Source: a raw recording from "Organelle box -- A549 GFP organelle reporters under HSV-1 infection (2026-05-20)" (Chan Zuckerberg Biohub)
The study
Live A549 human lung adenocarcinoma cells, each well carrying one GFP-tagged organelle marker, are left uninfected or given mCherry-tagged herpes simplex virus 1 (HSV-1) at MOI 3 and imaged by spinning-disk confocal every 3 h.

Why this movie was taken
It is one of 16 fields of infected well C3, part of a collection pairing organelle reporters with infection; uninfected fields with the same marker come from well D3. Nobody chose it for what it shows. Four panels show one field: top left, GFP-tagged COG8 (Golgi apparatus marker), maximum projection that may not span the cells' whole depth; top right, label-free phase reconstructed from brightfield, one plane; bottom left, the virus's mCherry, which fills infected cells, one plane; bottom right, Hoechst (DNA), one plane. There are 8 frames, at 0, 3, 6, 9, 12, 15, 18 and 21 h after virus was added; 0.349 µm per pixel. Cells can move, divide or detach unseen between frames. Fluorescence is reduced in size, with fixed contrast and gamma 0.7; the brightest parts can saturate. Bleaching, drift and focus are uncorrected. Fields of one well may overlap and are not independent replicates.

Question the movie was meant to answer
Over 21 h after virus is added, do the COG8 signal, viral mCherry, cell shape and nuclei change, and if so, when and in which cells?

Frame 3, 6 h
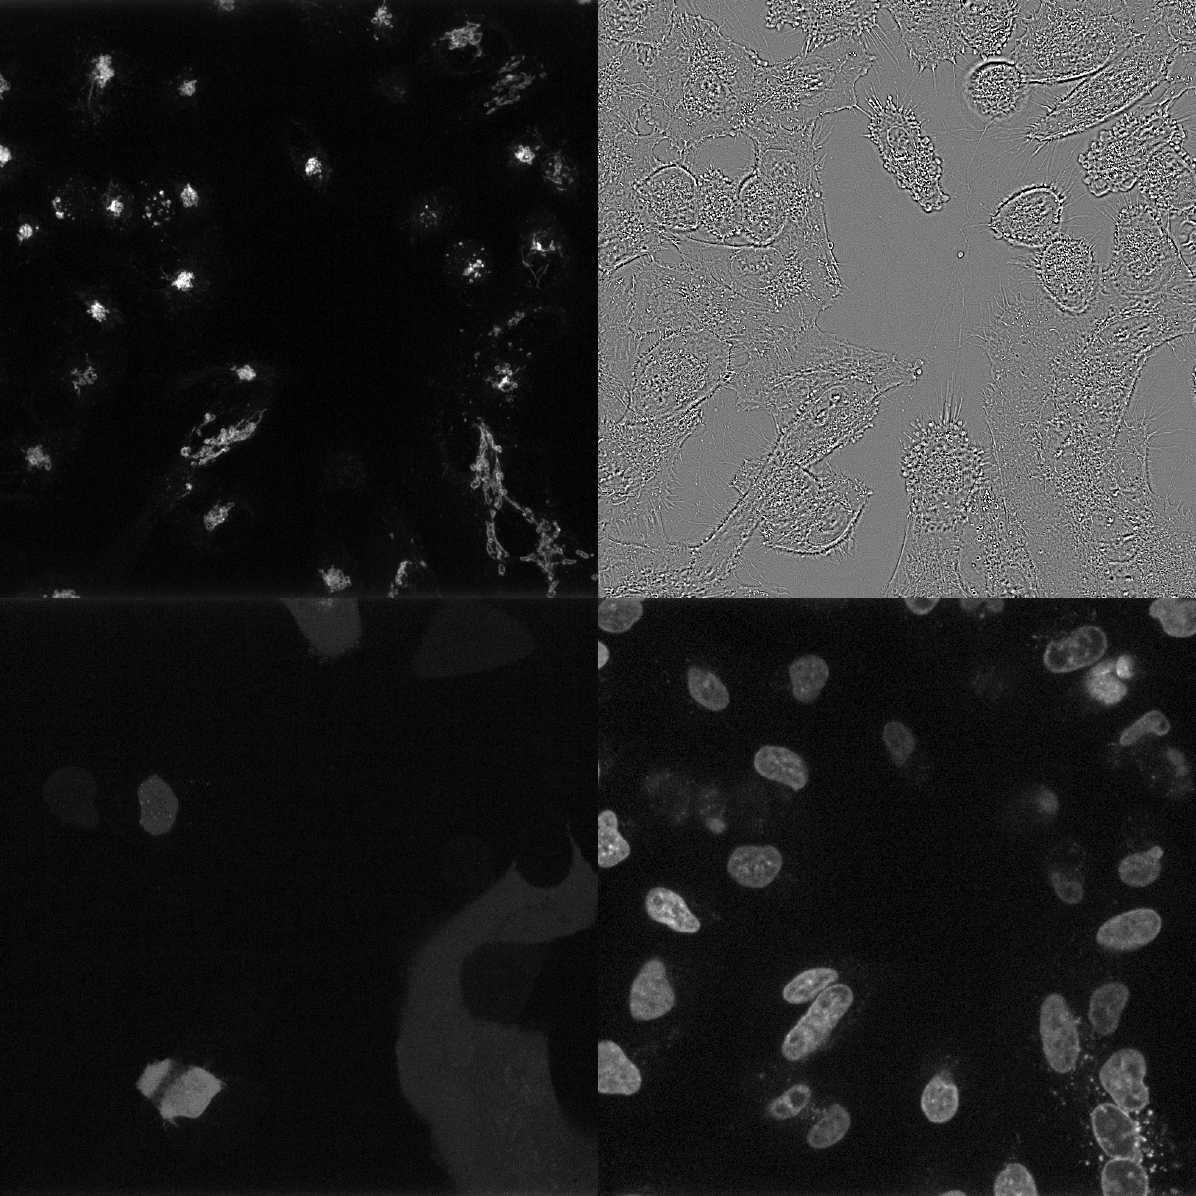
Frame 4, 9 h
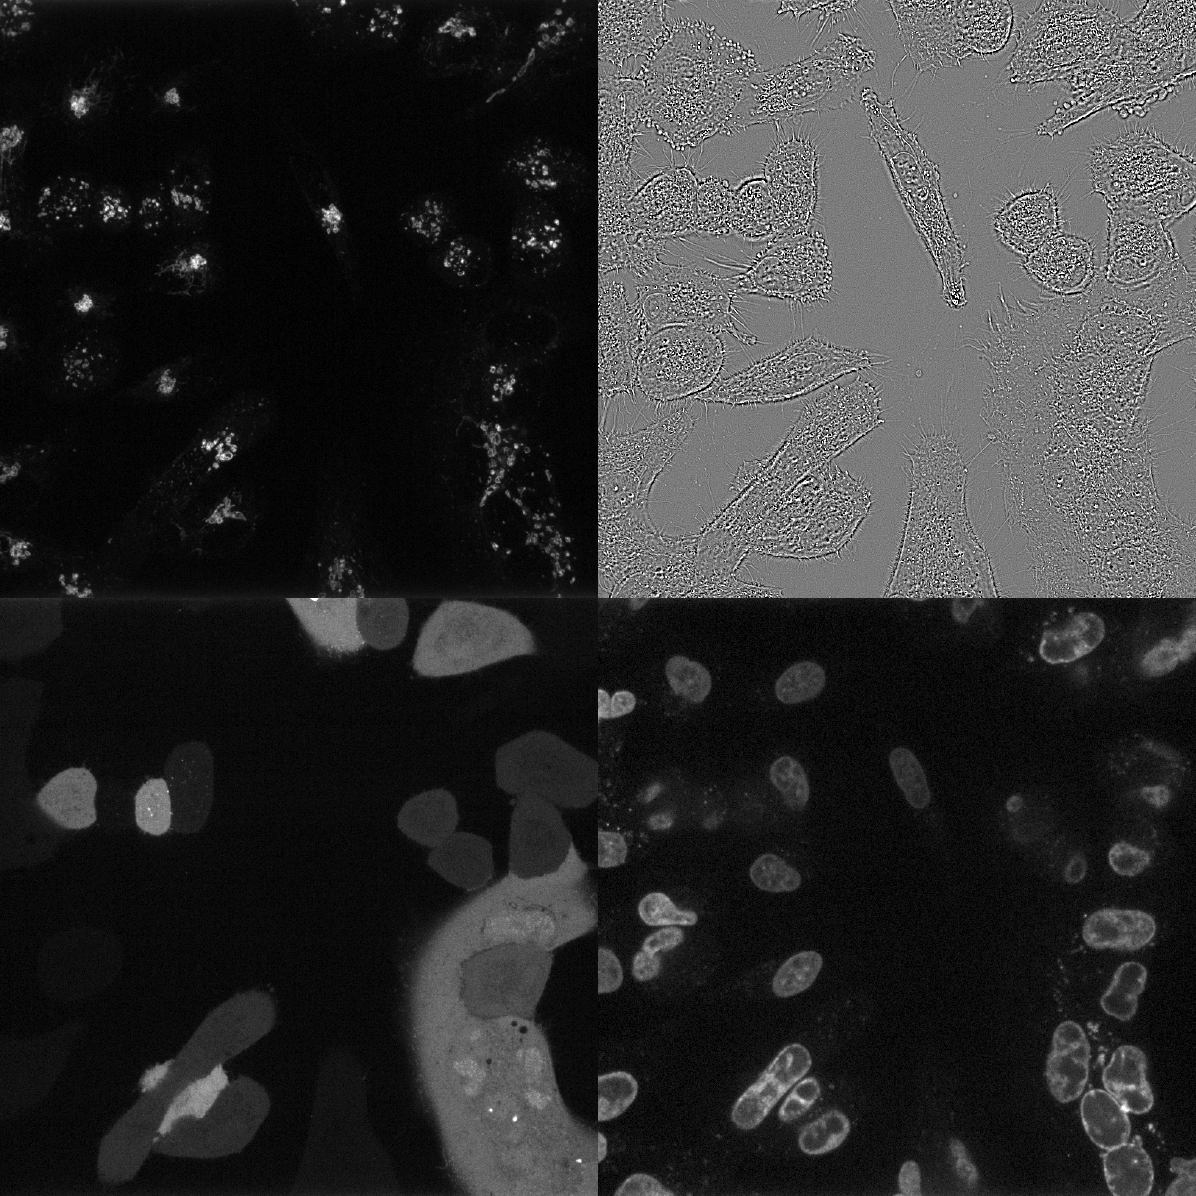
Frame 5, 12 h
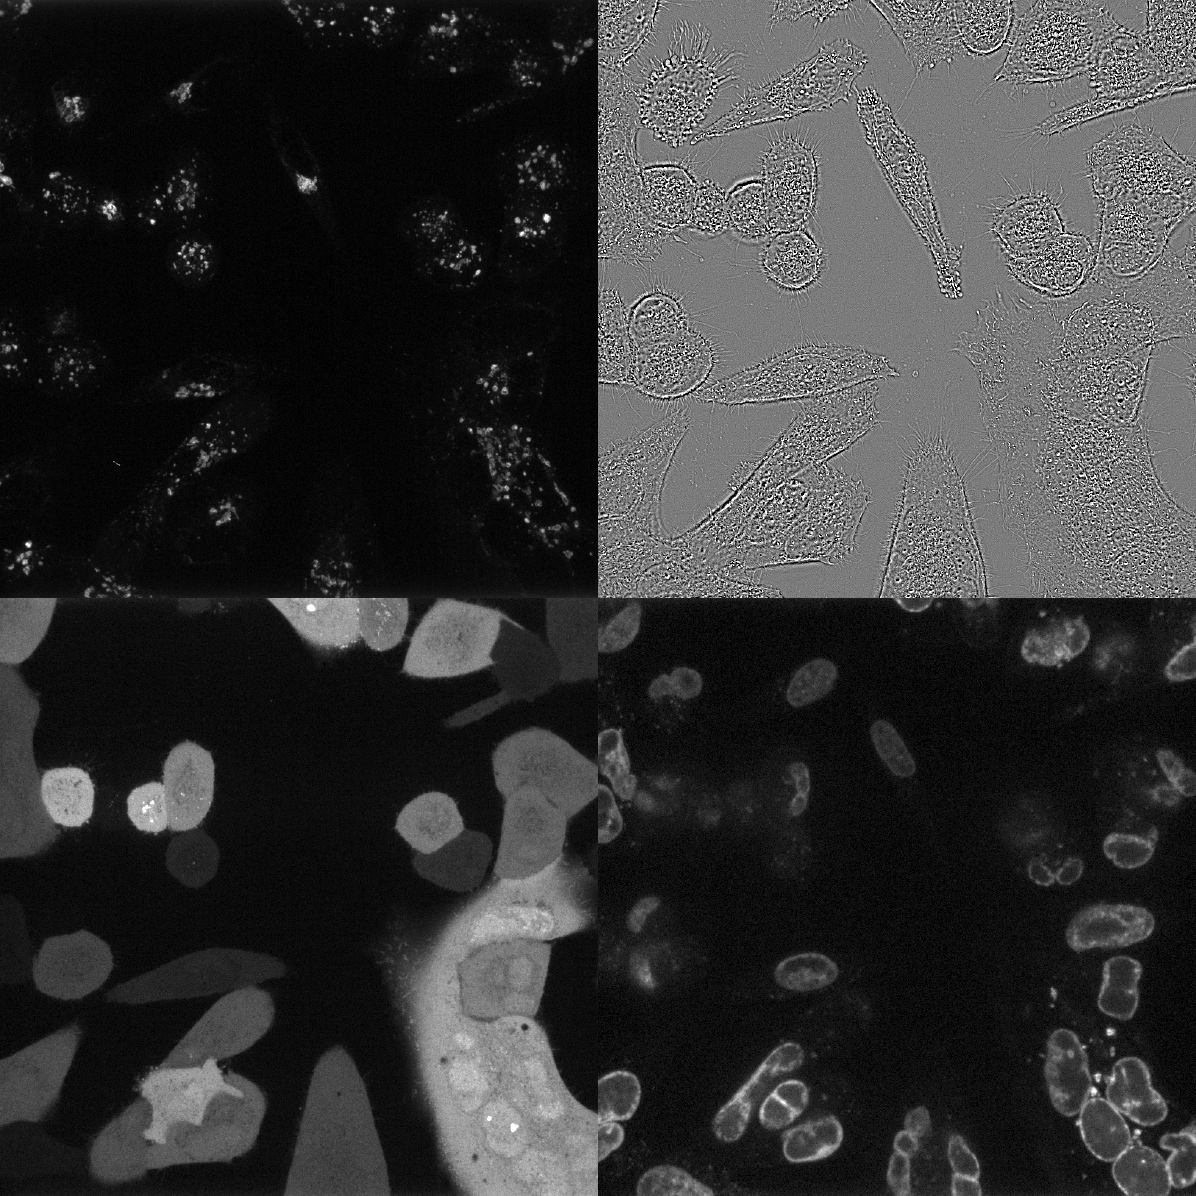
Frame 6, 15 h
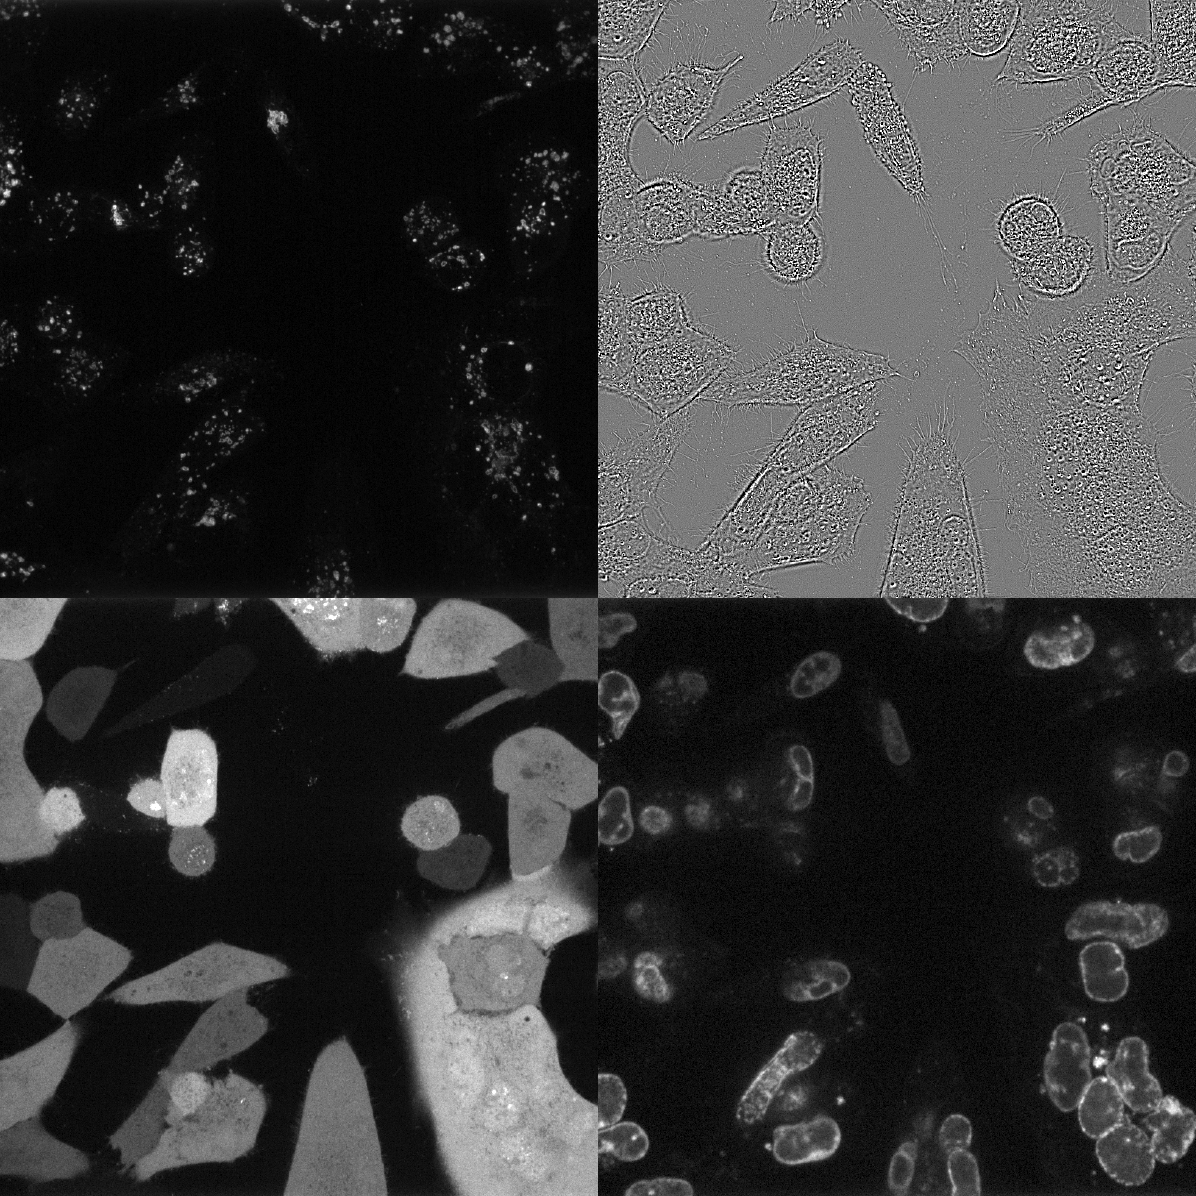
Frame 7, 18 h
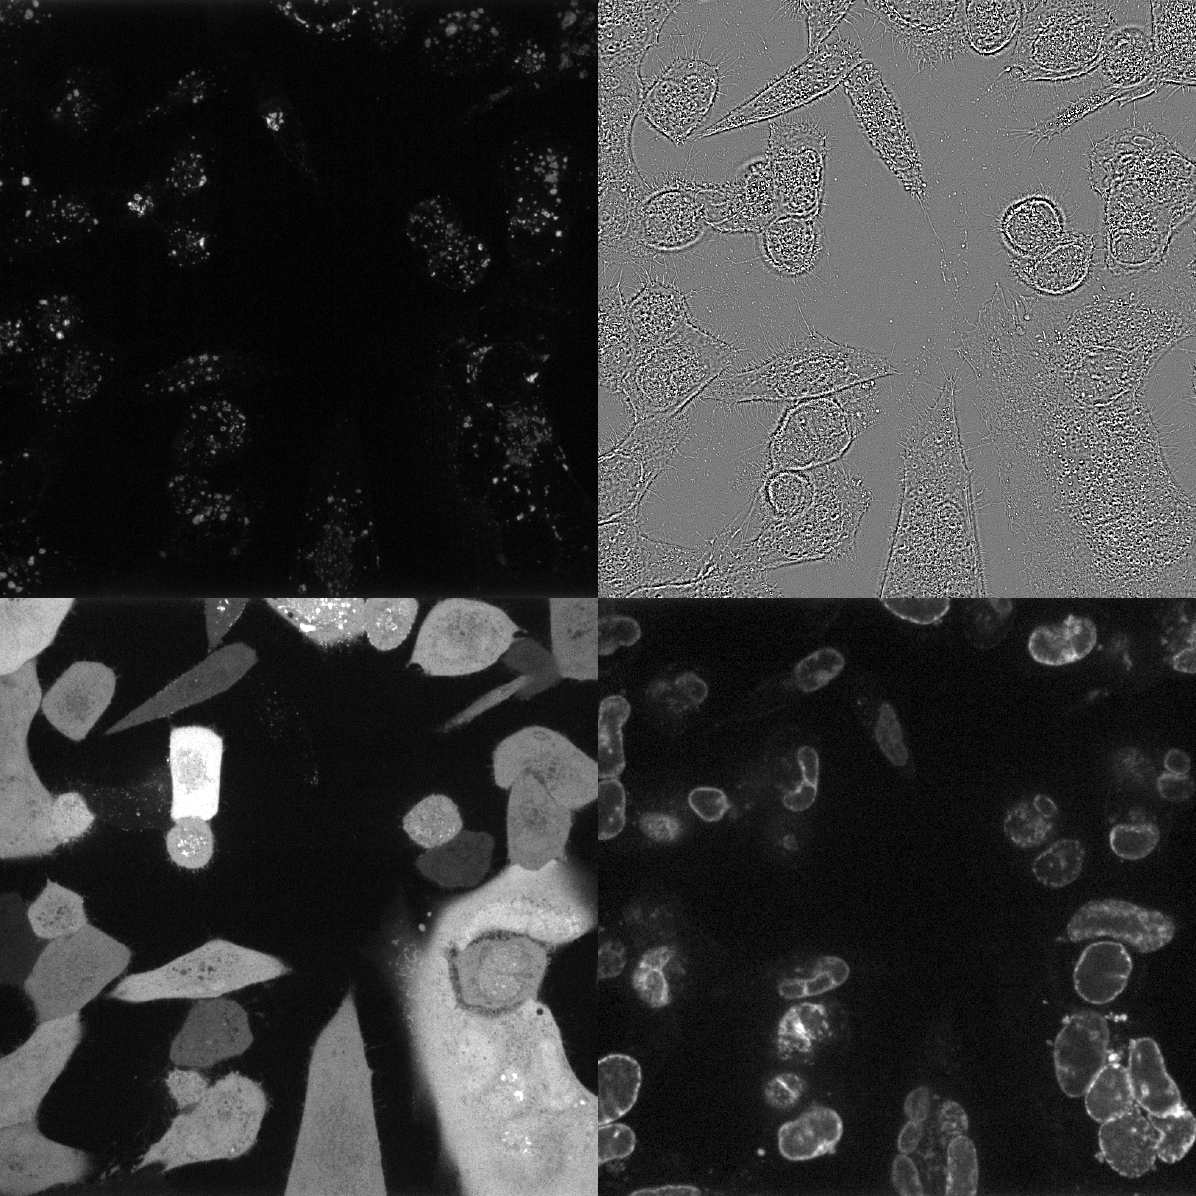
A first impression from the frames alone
One infected cell stays unfused for 15 h inside a syncytium, and an mCherry-poor rim opens around it. Seen: at 6 h uniform mCherry spans about five nuclei but skips this cell, which is barely above background. From 9 h it brightens on its own, stays dimmer than its surroundings and keeps a sharp edge. By 18-21 h it is rounder, a dark rim separates it from the syncytium, and a syncytial nucleus curves around it. Established: HSV-1 fusion needs viral glycoproteins on one membrane and a receptor on the other, and gD in an infected cell can sequester receptors. Inference: the cell may lack accessible receptor, may have been infected in time to block fusion, may lie above or below the syncytium, or may be becoming enclosed by it (cell-in-cell). The rim could be retraction, a vacuole-like space or thinned cytoplasm.

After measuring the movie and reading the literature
Unfused infected cell becomes ringed by a syncytium
In one case, several herpes-infected lung cells merged into a giant cell between 3 and 6 hours while a neighbour in its concave edge stayed separate for at least 15 hours, shrank back leaving a thin dim gap, and was ringed by the giant cell in the imaged plane in the last frame.

First, what is missing. There is one such cell, in one plane, and no membrane z-stack, photobleaching or receptor stain; true internalisation and the cause of non-fusion are untested.

Between 3 and 6 h after HSV-1 was added, several A549 cells at the lower right merge. At 3 h they have separate compact COG8 bodies and phase outlines; at 6 h one even mCherry territory holds about five nuclei. One neighbour in the concave edge does not join. Its viral mCherry rises by itself from 0.018 at 6 h to 0.39 at 15 h, and ends below the syncytium (0.39 vs 0.57 at 21 h). It keeps a sharp border, its own nucleus with DNA at the margin from 9 h, and its own Golgi fragments. The step narrows at 12 and 18 h but never closes.

The rim is real: 14 of 24 sectors dip at 21 h, typically 2-3 µm wide, while the cell outline falls from 815 to 592 µm². It is not empty, about 15 times open medium. Measured circularity does not rise, so rounding is judged by eye. The cell was not enclosed from the start: its right side faced medium until 18 h, and a strip closes it only in the last frame.

Staying unfused is ordinary here. Of 21 hand-picked contacts in four infected fields, 17 keep at least a 1.3-fold difference at 15 and 21 h, including a second neighbour of the same syncytium; two were uninformative. Two others went against a fusion window that shuts at 6 h: the brighter cell dimmed as its partner brightened between 15 and 18 h, as late fusion would give. So published gD-driven loss of nectin-1 by 6 h (PMC10950026) and preference of a syncytial gB mutant for uninfected partners (PMC5962101) are possible causes, not shown ones, and any block is incomplete.

The best reading is retraction of an unfused infected cell while the syncytium spreads round it. A similar crescent opens between two cells in C3_14. Engulfment remains open: the ring is closed in-plane and a host nucleus bends, as described for entosis in PMC8534218, but none of three other infected fields shows a full ring. mCherry is a single plane, so projection did not create the ring; a focus change or the 3 h spacing could affect how it appears.

The dataset has no paper. What is left as new is one HSV-1 example of a neighbour ringed in this way; the components are known.

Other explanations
1. Cell-in-cell engulfment, rim = vacuole-like space (about 20%). For: ring closed in-plane at 21 h; bent host nucleus; inner cell with a gap, as described for entosis (PMC8534218). Against: open on one side to 18 h; one cell, one plane, one closing frame; 0 of 3 other movies.
2. The cell lies above or below a thin syncytial skirt and the rim is thinned cytoplasm (about 15%; may combine with the others). For: rim is about 15 times open medium. Against: at 6 h the cell is far dimmer than the syncytium, and its right edge meets medium directly.
3. Something special to this cell: no receptor, or infection timed to block fusion (about 6%). Against: 17 of 19 informative contacts also stay unequal. Not directly tested.
4. Small fusion pore with slow leakage (about 3%). For: some narrowing of the step at 12 and 18 h. Against: it reopens at 21 h, and likely late fusions elsewhere nearly equalise within one 3 h interval.
5. Display, focus or drift artefact (about 1%): gamma was undone, saturation is negligible, and phase shows a circular outline at 21 h. mCherry and Hoechst are single planes, not projections, so overlap from projection cannot create the ring; but a focus or height change could alter apparent rim width or reveal the strip. The 3 h excerpting hides how the strip closed. Only GFP is a projection, so Golgi ownership near the border is less certain.

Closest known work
PMC8534218 (review, opened at passages), nearest for the geometry: entosis gives a vacuole round a live inner cell and a crescent host nucleus; it cites SARS-CoV-2 spike syncytia internalising lymphocytes, lymphoblasts and monocytes. Same: syncytium as host, ring and bent nucleus. Differs: leukocytes in coronavirus-spike syncytia, not an infected neighbour of the same type with HSV-1.
PMC10950026 (opened at passages), nearest for the lack of fusion: newly made gD depletes nectin-1 in HSV-1-infected keratinocytes by 6 h, in line with superinfection exclusion. Differs: no cell-cell fusion followed.
PMC5962101 (opened at passages): a gB syncytial HSV-1 mutant prefers adjacent uninfected cells; wild type makes syncytia when given salubrinal. Differs: Vero, bulk counts, no enclosed cell.
PMC12499918 (opened at passages): HSV-1 syncytial variants; the passages read describe no enclosed unfused cell.
Left as new: one HSV-1 example, by time-lapse, of an infected unfused neighbour being ringed by a syncytium as a gap opens.

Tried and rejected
Rejected: a fusion window closing for good at 6 h (two apparent late equalisations). Rejected: territory as a wholly pre-existing giant cell (separate Golgi bodies and outlines at 3 h). Rejected: saturation. Not used: automatic count of touching regions (includes halos and nuclei); nuclear segmentation at 15-21 h and fixed-threshold core (merged or leaked); watershed contour at 15 h, and areas from those at 18-21 h that included the rim.

